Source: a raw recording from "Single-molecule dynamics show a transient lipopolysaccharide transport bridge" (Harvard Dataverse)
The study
The authors film single dye-labelled subunits of the machine (LptA, B, C, D or E), which carries LPS from the inner to the outer membrane, in bacteria inferred to be live Escherichia coli. Fast recordings (0.1 s per frame) are for tracking; slower ones are for spot lifetimes.

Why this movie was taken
It is one of many recordings comparing cells treated with an inhibitor of LPS synthesis (LpxC) with untreated controls. Here treatment was at half the MIC for 90 min (file name; compound unknown); nothing is added during the movie. Yellow to white: LptB, the cytoplasmic ATPase of the inner-membrane complex (identity inferred from strain number; tag and dye unknown). Blue: cell bodies from one inverted phase-contrast still taken about 24 s earlier, repeated in every frame, so it cannot show change and may be offset. Single panel, TIRF: only the cell side next to the coverslip is lit. 150 frames, 0.10 s apart, 0 to 15.2 s, the start of a 51 s recording; 30.7 µm spot-rich crop, 0.080 µm per pixel. Smoothed, static background subtracted, fixed contrast (brightest objects saturate), no bleach or drift correction. Spots are diffraction-limited and may vanish by bleaching, blinking or leaving the lit zone; some may be dye on the glass.

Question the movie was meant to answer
How do single LptB molecules move, or not move, when LPS synthesis is inhibited, compared with untreated cells?

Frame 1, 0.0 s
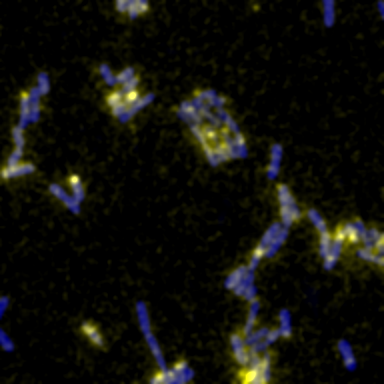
LptB is the cytoplasmic ATPase of the LPS exporter. In other work, two LptB subunits power LptF and LptG, which lift LPS out of the inner membrane and pass it through LptC onto a periplasmic bridge of LptA, leading to the LptD/E translocon in the outer membrane. A complex joined to that bridge should be tethered to both membranes and barely move, whereas an unbridged LptB2FG complex should diffuse within the inner membrane and LptB free in the cytoplasm should move much faster. LpxC catalyses the committed step of lipid A synthesis, so inhibiting it starves the machine of cargo. The recording asks whether LptB then stays anchored or is released.

After 90 min at half the MIC, the cells still look like intact rods, single or in small clusters, so the drug has not grossly disrupted their shape. Labelled LptB is unevenly distributed among them: several isolated rods are almost dark, one cell of a V-shaped pair has a compact spot at its pole, and the large raft holds several spots over a hazier signal. The brightest patches in crowded clusters probably contain several molecules. The haze could be fast-moving LptB, but also autofluorescence or out-of-focus dye, and one frame cannot separate anchored from mobile molecules.

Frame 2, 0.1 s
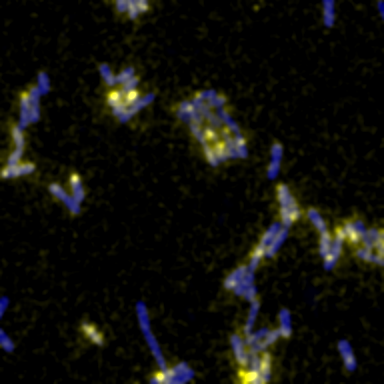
Some LptB molecules are already behaving as slow or bound rather than free. The spots at the pole of the V-shaped pair, at the tip of the cell pair in the central chain and in the upper cluster stay in place, within the blur of a spot, over 0.1 s. An unbound cytoplasmic protein of this size would typically cross a micrometre or more in that time and smear into haze, so these spots probably report LptB held in a membrane complex, or dye stuck to the glass. One step cannot separate a bridged complex from LptB2FG drifting slowly in the inner membrane, which might move only 0.1 to 0.3 µm.

Elsewhere the signal is less steady: a spot appears at the broad end of the wedge-shaped pair, another sharpens in the upper cluster, and one in the bottom cluster fades. Binding and release could do this, but so could blinking, movement through the lit zone or photon noise, so none yet counts as an exchange event.

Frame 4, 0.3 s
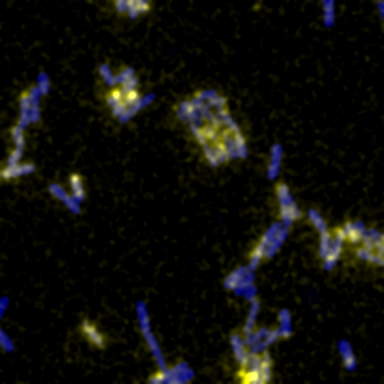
LptB seems to be in at least two states: a few molecules stay put for 0.3 s, while others remain compact for only a frame or two. The right-hand spot of the upper cluster and the one near the tip of the V-shaped cells beside the right-hand cluster hold position to within a spot's width, as expected for LptB in a bridged complex. Slow LptB2FG or dye on the glass is still possible.

The raft's compact spots give way to a more even, patchy signal by 0.3 s. LptB diffusing within the membrane during the exposure could do this, but so could blinking or overlapping molecules in crowded cells. In the V-shaped pair, the polar spot dims as signal appears farther along the same cell; this may be movement, though no single track links the two.

The upper cluster's left spot dims and returns almost in place, so disappearance alone does not show release. The spot in the wedge-shaped pair has already dispersed, so it was not a stable arrival.

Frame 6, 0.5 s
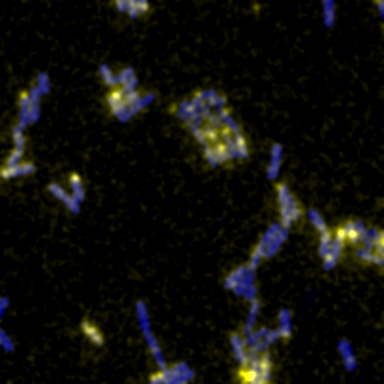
Several LptB molecules in the raft are held almost motionless. Three compact spots in its lower half sharpen at 0.4 s and keep their positions to well within a spot's width at 0.5 s. Two of these sites were already faintly visible at 0.3 s, so the even signal I described then was probably blinking or noise over bound molecules rather than LptB spreading through the membrane. This confinement fits complexes tethered by the LptA bridge, although 0.1 to 0.2 s is too short to exclude slow LptB2FG. A faint spot just outside the raft's outline may be dye on the glass.

The upper cluster's right-hand spot, steady until 0.4 s, is gone at 0.5 s, while its left neighbour persists. One dye bleaching or blinking, or LptB released into the cytoplasm, would look alike here. In the V-shaped pair the polar spot persists while signal farther along the cell fades, weakening the suggestion that LptB had moved there from the pole.

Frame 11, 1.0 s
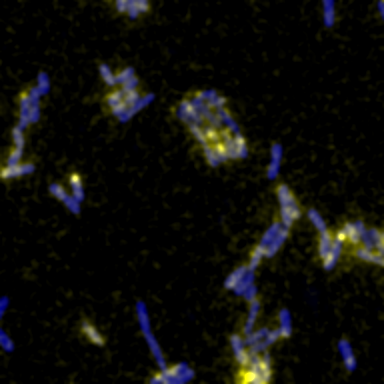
Some LptB remains confined long enough that unhindered drift in the inner membrane is becoming a poor explanation. Two spots in the raft's lower half, one where the V-shaped cells meet the right-hand cluster, and one at the joined tip of the same V-shaped cells all stay within about a spot's width from 0.5 to 1.0 s. By my earlier estimate, untethered LptB2FG should typically wander roughly 0.2 to 0.7 µm in that time. Tethering by an LptA bridge could explain this, so partial LpxC inhibition need not release every complex. But confinement alone does not prove a bridge: TonB, another inner-membrane protein that reaches into the periplasm, stays within about 0.27 µm (PMC5147803). Dye on the glass or clustered protein would also stay still. The polar spot in the isolated V-shaped pair also persists, though the curved pole could hide or limit movement.

Other LptB signals are lost. The upper cluster's left spot spreads and weakens over several frames and is absent by 0.9 to 1.0 s, while the contact spot's right-hand neighbour disperses into haze. Release is possible, but bleaching of overlapping dyes or movement through the lit zone fits equally well.

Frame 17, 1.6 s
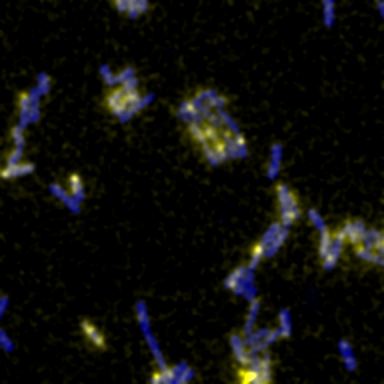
LptB at the contact between the V-shaped cells and the right-hand cluster stays put until its signal drops, rather than first drifting away. The spot dims at 1.3 to 1.4 s, recovers in place at 1.5 s and falls by about half at 1.6 s, leaving faint signal at the same place. It held position to about 0.1 µm for 1.1 s, long enough for unhindered LptB2FG typically to wander some 0.3 to 1 µm, so tethering by the LptA bridge, or confinement within the membrane, is still likelier. The abrupt drop suggests one dye or a few going dark while others remain, but bleaching, blinking, LptB release and dye on the glass all remain possible. The spot at the joined tip of the same cells, about 1.9 µm away, stays lit.

At the tip of the cell pair in the central chain, LptB signal builds from 1.1 s and fluctuates at one place through 1.6 s. A spot sat near this tip at 0.1 s, so this is probably blinking or renewed occupancy of one site. The raft's two lower spots remain in place and no dimmer on average than before, so some LptB is still held there.

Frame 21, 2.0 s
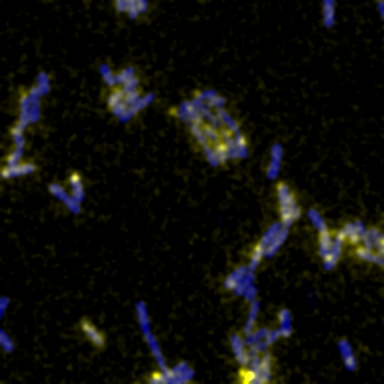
The raft still holds LptB in place. One lower spot keeps its position to about 0.1 µm from 1.6 to 2.0 s and has now been held for roughly 1.5 s, and a spot at the raft's edge is equally still. The raft's other lower spot brightens in place at 1.7 s, then fades by 1.9 to 2.0 s without visibly moving. Bridged complexes could explain this, and the fading could be blinking, bleaching or release.

At the tip in the central chain, the compact signal weakens after 1.6 s and stretches into a streak along the thin cell, with the tip partly recovering at 1.9 s. Some LptB may be moving in this cell, but a bound molecule blinking beside others would look similar.

The V-shaped cells hold LptB at two separate places. Their joined tip has carried a spot in every frame since the start. At the contact with the right-hand cluster, the signal that dropped at 1.6 s is compact again by 1.9 s and within 0.1 µm of its old position, so that drop was not permanent and does not show release.

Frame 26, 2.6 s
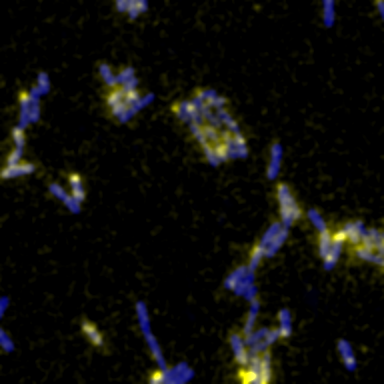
LptB signal builds up again at a site that already held it, rather than arriving along a visible track. The contact between the V-shaped cells and the right-hand cluster, bright from 0.5 to 1.5 s and fainter at 2.1 s, strengthens from 2.3 s and is the brightest spot there by 2.6 s, within about 0.2 µm of where it was. A single dye switching on would normally do so in one step, so this uneven rise probably involves several overlapping molecules, or LptB slowing or moving deeper into the lit zone at this crowded contact. New recruitment is possible but not shown. In the upper left chain, the mid-chain spot also brightens in place.

Existing sites still look anchored. The V-shaped cells' joined tip and the isolated V-shaped pair's pole keep their spots for the full 0.6 s, and the raft's lower spot dims at 2.2 s but returns within about 0.2 µm. The raft-edge spot fades after 2.1 s without visibly moving or being lost, so a change in brightness alone shows neither release nor bleaching.

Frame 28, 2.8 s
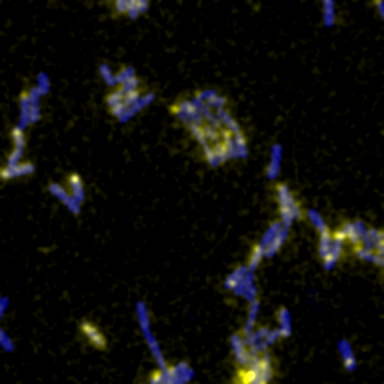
LptB stays held at several sites. The isolated V-shaped pair's pole and the joined tip of the other V-shaped cells keep their spots throughout. At the joined tip, signal fills one arm at 2.7 s and is gone at 2.8 s while the tip spot stays put. Mobile LptB may be sharing that cell with a held molecule, but one frame of haze could be flicker.

At the contact with the right-hand cluster, signal spreads and dims at 2.7 s, then is compact and bright again at 2.8 s, so the build-up there has not been lost. In the upper left chain, the spot in the upper cell flares at 2.6 s and then dims by about half in place, while the mid-chain spot stays bright. Blinking would explain this, as would overlapping bound molecules; lasting recruitment is not shown.

The raft's lower spot is lost by 2.7 s. A site about 1 µm away brightens at 2.8 s, but no track links them, so this is not evidence of a hop. A spot just outside one raft corner holds still and may be dye on the glass.

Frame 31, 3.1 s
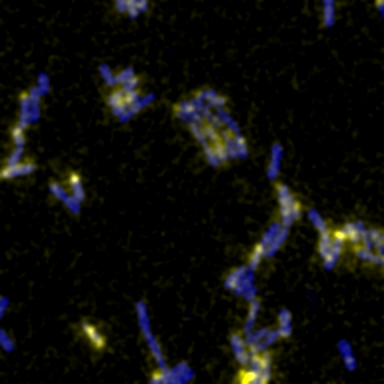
Several LptB molecules remain confined, and the contact beside the right-hand cluster looks like a lasting site. Its signal stays in place and steadily bright from 2.8 to 3.1 s, and with weaker spells near 1.6 and 2.1 s it has carried LptB since 0.4 s. Tethered complexes would explain this, but overlapping molecules in touching cells would too, and recruitment is still not shown.

The joined tip's spot dims and recovers without moving. The isolated V-shaped pair's polar spot also persists. The compact signal in the thin cell of the central chain stays close to its neighbour, with no visible travel along the cell.

LptB in the small wedge-shaped cell cluster below that cell flares at 2.8 s, then falls back at 2.9 to 3.0 s to a weaker spot at the same place, so this is flicker rather than loss. The spot outside the raft corner weakens at 2.9 s. Blinking and, where a signal is weak, photon noise are enough to explain these changes.

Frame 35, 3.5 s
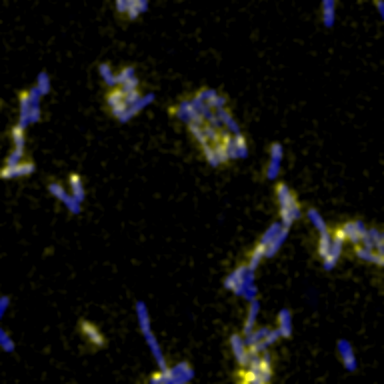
Several LptB molecules are still held, while their signals rise and fall without visible travel. At the contact beside the right-hand cluster, the spot stays bright and within about 0.2 µm through 3.5 s, so this site has been compact for over 1 s since its recovery. The joined tip's spot is as still, and brightens at 3.4 s. Fluctuation without displacement fits dyes flickering on tethered complexes, though overlapping molecules remain possible.

The wedge-shaped pair loses LptB signal at its broad end by 3.3 s but keeps it at its narrow tip. Both sites are visible at 3.2 s, so this is not one molecule crossing the cell.

In the raft, an inner spot peaks at 3.3 s and lies about 0.4 µm away by 3.5 s, either slow membrane drift or a neighbouring molecule; the edge spot beside it stays put. In the isolated lower-left rod, signal along most of the cell dims, with no resolvable single-molecule motion.

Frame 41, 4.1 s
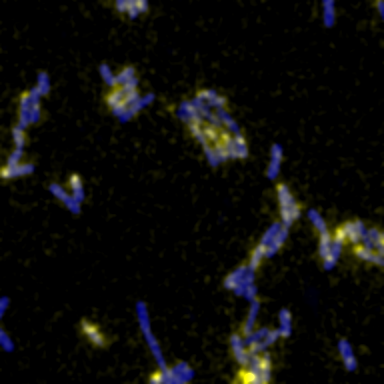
Several LptB sites keep flickering without moving, which still fits tethered complexes better than LptB2FG wandering in the membrane. The isolated V-shaped pair's pole has carried signal at most times since the recording began, although over 4 s this could be several molecules, or protein retained at the pole, rather than one bridged complex. The joined tip's spot dims around 3.8 s and is bright again in place at 4.0 s. In the raft, the inner spot stays where it was at 3.5 s, so its earlier 0.4 µm shift was more likely a neighbouring molecule than continuing drift.

At the contact beside the right-hand cluster, LptB signal stays compact until 3.9 s, then weakens and broadens toward the cluster by 4.1 s. Release into the membrane could do this, but so could bleaching that exposes dimmer neighbours.

Other LptB signals are brief: one flares in the small wedge-shaped cluster at 3.8 s, and others last 0.2 to 0.3 s where the thin rod meets the bottom cluster. These could be short stops by mobile LptB, or blinking.

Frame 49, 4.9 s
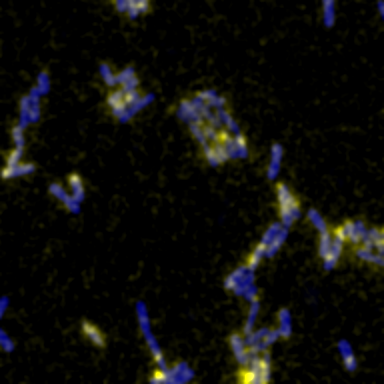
LptB is still held at fixed sites, and the contact beside the right-hand cluster no longer suggests release: its signal is compact again by 4.4 s and stays within about a spot's width through 4.9 s, so the broadening I noted at 4.1 s was probably flicker among overlapping molecules. The raft's inner and edge spots also keep their places, the inner one dimming at 4.6 s and recovering.

One held LptB signal ends cleanly. In the upper cell of the upper left chain, a spot that has stayed within about 0.1 µm since the start goes from steady brightness at 4.4 s to background at 4.5 s. A single step after 4.5 s in one place fits one or very few labelled LptB, but bleaching, a long dark state and release into the fast cytoplasmic pool would look alike.

The thin cell of the central chain gains LptB signal. A diffuse streak resolves at 4.5 s into spots about 1 µm apart, and the one at the cell's lower end then strengthens to 4.9 s. Mobile LptB may be captured there, but the gradual rise and absence of a track fit blinking or several molecules equally well. A one-frame spot in the thin rod above the bottom-left cluster at 4.9 s is too brief to call binding.

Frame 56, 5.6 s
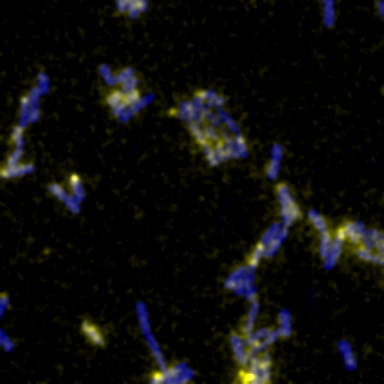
A long-held LptB signal is lost at the joined tip of the V-shaped cells. It has been lit in every frame since the start, within about 0.1 µm, and falls at 5.0 s from full brightness to near background, with no outward track. It does not recover by 5.6 s. One such step after 4.9 s fits one or very few dyes, so this site comes closer than the crowded contact to showing a single LptB molecule. Bleaching would end it this way, as would release from the membrane complex or a long dark state.

Other LptB remains confined. The raft's edge spot strengthens from 5.0 s, peaks near 5.4 s and dims by about half at 5.6 s, all in one place, while the inner spot beside it fades over 5.1 to 5.4 s to background. The contact beside the right-hand cluster dims by 5.6 s without shifting. The isolated V-shaped pair's pole stays bright and fixed, and the lower end of the central chain's thin cell keeps its signal.

Briefer signals include the spot in the thin rod above the bottom-left cluster, gone by 5.0 s, and one in the lower-right rod, lost by 5.4 s. A spot reappears outside the raft's corner, possibly dye on the glass.

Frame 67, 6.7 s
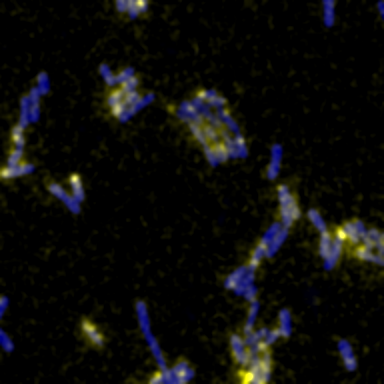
LptB at the contact beside the right-hand cluster remains confined: its spot flares at 5.8 s, dims at 6.0 s, then stays bright from 6.1 to 6.7 s, all within about a spot's width. Since its recovery at 2.3 s this site has lasted over 4 s, but its uneven brightness suggests several overlapping LptB molecules, so its persistence does not give the lifetime of one bridged complex. The isolated V-shaped pair's pole also keeps its spot.

In the raft, a lower site flickers in place around 6.3 to 6.6 s, while the lower edge spot recovers and fades without travelling; blinking on held complexes or brief binding would fit. The inner site beside the edge stays dark. The wedge-shaped pair carries more diffuse signal, with one compact spot in its body at 5.7 to 5.8 s that is not held, perhaps mobile LptB.

The other V-shaped cells have not regained a joined-tip spot. After nearly 5 s without a dark frame, 1.7 s of darkness makes bleaching or release the likelier cause of that loss, though a long dark state remains possible.

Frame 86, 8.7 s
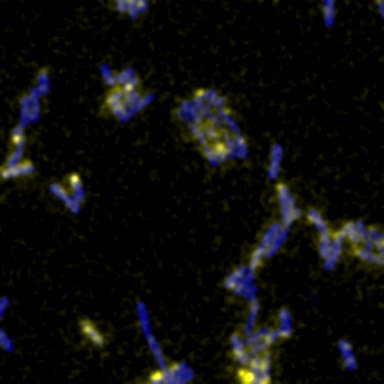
LptB signal at the contact beside the right-hand cluster is lost abruptly, without a visible escape track. The spot dims at 7.3 s, is bright again within about 0.3 µm by 7.8 s, and is still compact at 8.1 s; by 8.2 s it has dropped to haze and stays so to 8.7 s. A final step after uneven flicker suggests the last of several overlapping dyes bleaching, LptB leaving for the fast cytoplasmic pool, or a long dark state.

Other LptB still looks held. A raft site that was only patchy at 6.7 s becomes a compact spot by 8.1 s and stays in place to 8.7 s, while the isolated V-shaped pair's pole keeps its spot. A spot in the cluster at the foot of the thin lower-left rod is equally still; it has been lit since the recording began.

In the wedge-shaped pair, a body site flashes at 7.3 s and again at 7.7 to 7.8 s, about 0.1 µm apart, with dark frames between, and is gone by 7.9 s. Each flash lasts only 0.1 to 0.2 s, so this could be LptB touching the membrane briefly or one bound dye blinking; it does not show a hold of half a second.

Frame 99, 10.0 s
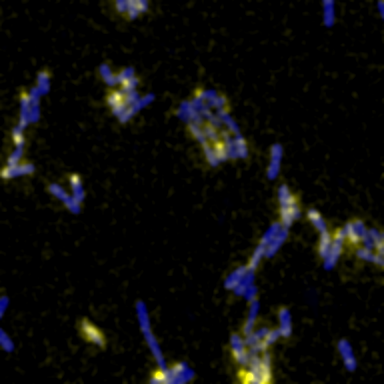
LptB disappears from the wedge-shaped pair's narrow tip just as signal rises in its body. The tip has been lit, in place, for most of the recording, and drops to background in one frame at 9.9 s; the body site, about 2 µm away, brightens at 10.0 s. LptB released from the tip and recaptured could do this, but the body already had a spot at 9.4 s and no track joins them, so bleaching at the tip and chance binding or blinking in the body fit as well.

LptB signal returns to the contact beside the right-hand cluster, so the loss at 8.2 s was not final. A compact spot reappears by 9.3 to 9.4 s, flickers through 9.8 s and weakens by 10.0 s. In the upper left chain, a spot comes back at 9.1 s within about 0.1 µm of the one lost at 4.5 s. Two losses followed by recovery at the same place suggest long dark states of dye on held complexes, or fresh LptB binding at favoured sites.

The raft's edge spot is bright at 8.9 s, dims, returns within about 0.2 µm by 9.4 s and is nearly gone at 10.0 s. Its lower site is compact again in place by 9.8 s, and the isolated V-shaped pair's pole keeps its spot.

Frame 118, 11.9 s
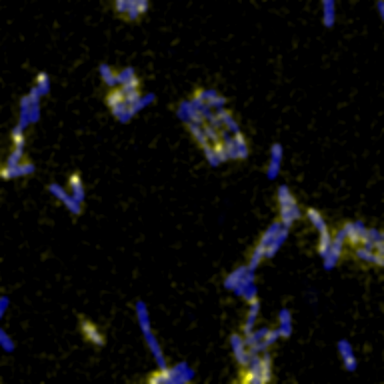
One LptB in the upper cluster shows the clearest slow movement so far. A compact spot near the cluster's top sits still until 10.4 s, travels about 0.5 µm by 11.1 s without broadening, then stops there for about 0.7 s and is almost gone by 12.0 s. This speed suits LptB2FG drifting in the inner membrane and then being held; two molecules trading brightness should have widened the spot. The brighter spot below it also wanders, over about 0.5 µm between 10.0 and 11.7 s, before leaving only patchy signal, but it may contain several molecules.

In the wedge-shaped pair, the body spot stays within about 0.1 µm from 10.0 to 10.7 s, then lies 0.3 µm away until 11.4 s and vanishes. That could be a small drift or a neighbouring molecule. The spot regained at 9.1 s in the upper left chain ends in one frame at 10.4 s without moving, as bleaching, blinking or release would.

Elsewhere LptB stays confined. The cluster at the foot of the thin lower-left rod, lit since the start, spreads its signal among neighbouring spots at 11.6 to 11.9 s. The contact beside the right-hand cluster regains a compact spot at 11.0 to 11.3 s and is hazy by 11.9 s. The raft's lower site and the isolated V-shaped pair's pole persist.

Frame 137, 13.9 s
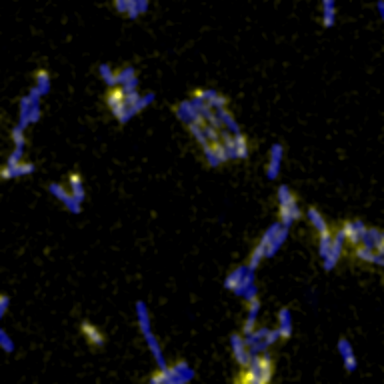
LptB returns to sites where I had suggested the last dyes were bleached or released, so those losses at 11.6 to 11.9 s were not shown to be final. In the upper cluster, a bright spot forms by 12.5 s, disperses at 13.6 s and is compact again at 13.9 s. The cluster at the foot of the thin lower-left rod is compact again by 12.2 s, about 0.4 µm from its earlier place, and weak from 13.7 s. Blinking on held complexes fits, as does fresh binding in crowded cells. The upper cluster's spot ends about 0.4 µm from its start, so slow drift or a neighbouring molecule is possible there.

The raft's edge site shows a steadier hold: its spot is bright from 12.4 to 13.3 s within about 0.1 µm, then flickers out in place.

In the upper left chain, the mid-chain spot dims at 12.0 s in the very frame in which another appears about 2.6 µm away in the lowest cell. No track links them, and they appear to lie in different cells, so this is probably coincidence. The new one stays within about 0.2 µm through 12.9 s and is lost by 13.3 s, perhaps a short-lived bound LptB or blinking. The chain's tip and the isolated V-shaped pair's pole keep LptB throughout.

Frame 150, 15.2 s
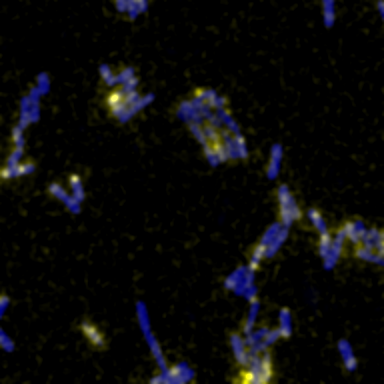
LptB in the upper left chain occupies separate sites, which switch on and off without visible exchange. The top tip's spot peaks at 14.1 s and is gone in place by 14.3 s, showing no slow departure. Mid-chain and lowest-cell spots then strengthen, staying within about 0.3 µm from 14.5 to 15.0 s before dimming. These two sites, more than 2 µm apart, are lit together, which weakens any idea that one molecule moved between them at 12.0 s. Brief tethering or blinking fits.

The upper cluster again suggests a less rigid state: its bright spot shifts about 0.4 µm between 14.1 and 14.8 s, then holds. That could be slow LptB2FG, but changing brightness among overlapping molecules could shift the spot too. A companion 0.8 µm away lasts only briefly.

The isolated V-shaped pair's pole still holds LptB. So confined LptB exists under partial LpxC inhibition, but this recording alone cannot say whether fewer molecules are anchored than in untreated cells.

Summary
LptB is the ATPase that, in other work, powers LptF and LptG to lift LPS out of the inner membrane and onto an LptA bridge to the outer membrane. A bridged complex should barely move, unbridged LptB2FG should drift within the inner membrane, and free LptB should blur into haze. In these partially LpxC-inhibited, still rod-shaped cells, the resolvable LptB is mostly confined. The joined tip of the V-shaped cells held a spot within about 0.1 µm in every frame for 4.9 s, then lost it at 5.0 s, and it did not return. The upper left chain's spot was lost in one frame at 4.5 s and the wedge pair's tip at 9.9 s. Other losses reversed: the upper left chain's spot returned from 9.1 to 10.3 s within 0.1 µm of its old place, and the contact beside the right-hand cluster, dark from 8.2 s, was compact again at 9.4 s. The isolated V-shaped pair's pole carried signal in every frame. The clearest drift was a compact upper-cluster spot that travelled about 0.5 µm between 10.4 and 11.1 s and then stopped. Signals usually ended in place, which bleaching or fast release would both produce.

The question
The movie answers the question partly. Some LptB stays confined for seconds after partial LpxC inhibition, best shown by the joined tip and the upper left chain's spot, while a few spots move slowly. In other work, blocking LpxC at the full MIC leads to degradation of LptA and LptD (PMC8727689), so confined LptB at half the MIC may mark surviving bridges. But confinement does not prove a bridge: TonB stays within about 0.27 µm of the inner membrane by itself (PMC5147803), and clusters or dye on the glass are not excluded. Two untreated recordings also contain long-held LptB spots; tracks of at least 0.8 s strayed by a median of 0.26 and 0.21 µm there, against 0.17 and 0.19 µm in this and another treated recording. The untreated spots are weaker against the background and so less precisely located, so this is not evidence of a difference. Whether inhibition frees LptB or shortens its binding needs more cells, matched labelling and bleaching controls; 0.1 s frames also favour seeing held molecules.

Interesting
1. LptB signal persists at one pole of the isolated V-shaped pair from 0.0 to 15.2 s, brighter than spots that vanish in one step. It could mark several retained complexes, exchanging molecules or a polar aggregate. The persistence is clear, but its cause is not. Co-imaging LptB with LptC or LptD and an aggregate marker, then bleaching the pole, would separate these.

2. The upper left chain's spot goes dark for over 4 s and returns to the same place. This could be rebinding at a favoured site or a long dye dark state; confidence in rebinding is low. Varying laser power, using a second dye and imaging fixed cells would test it, because blinking should persist after fixation.

3. The isolated lower-left rod stays bright while several other isolated rods are nearly dark. An untreated recording also contains one very bright cell, so this need not be a drug effect. It could reflect LptB abundance, labelling, autofluorescence or a damaged cell. Unlabelled controls, a viability stain and an independent LptB expression measure would distinguish them.

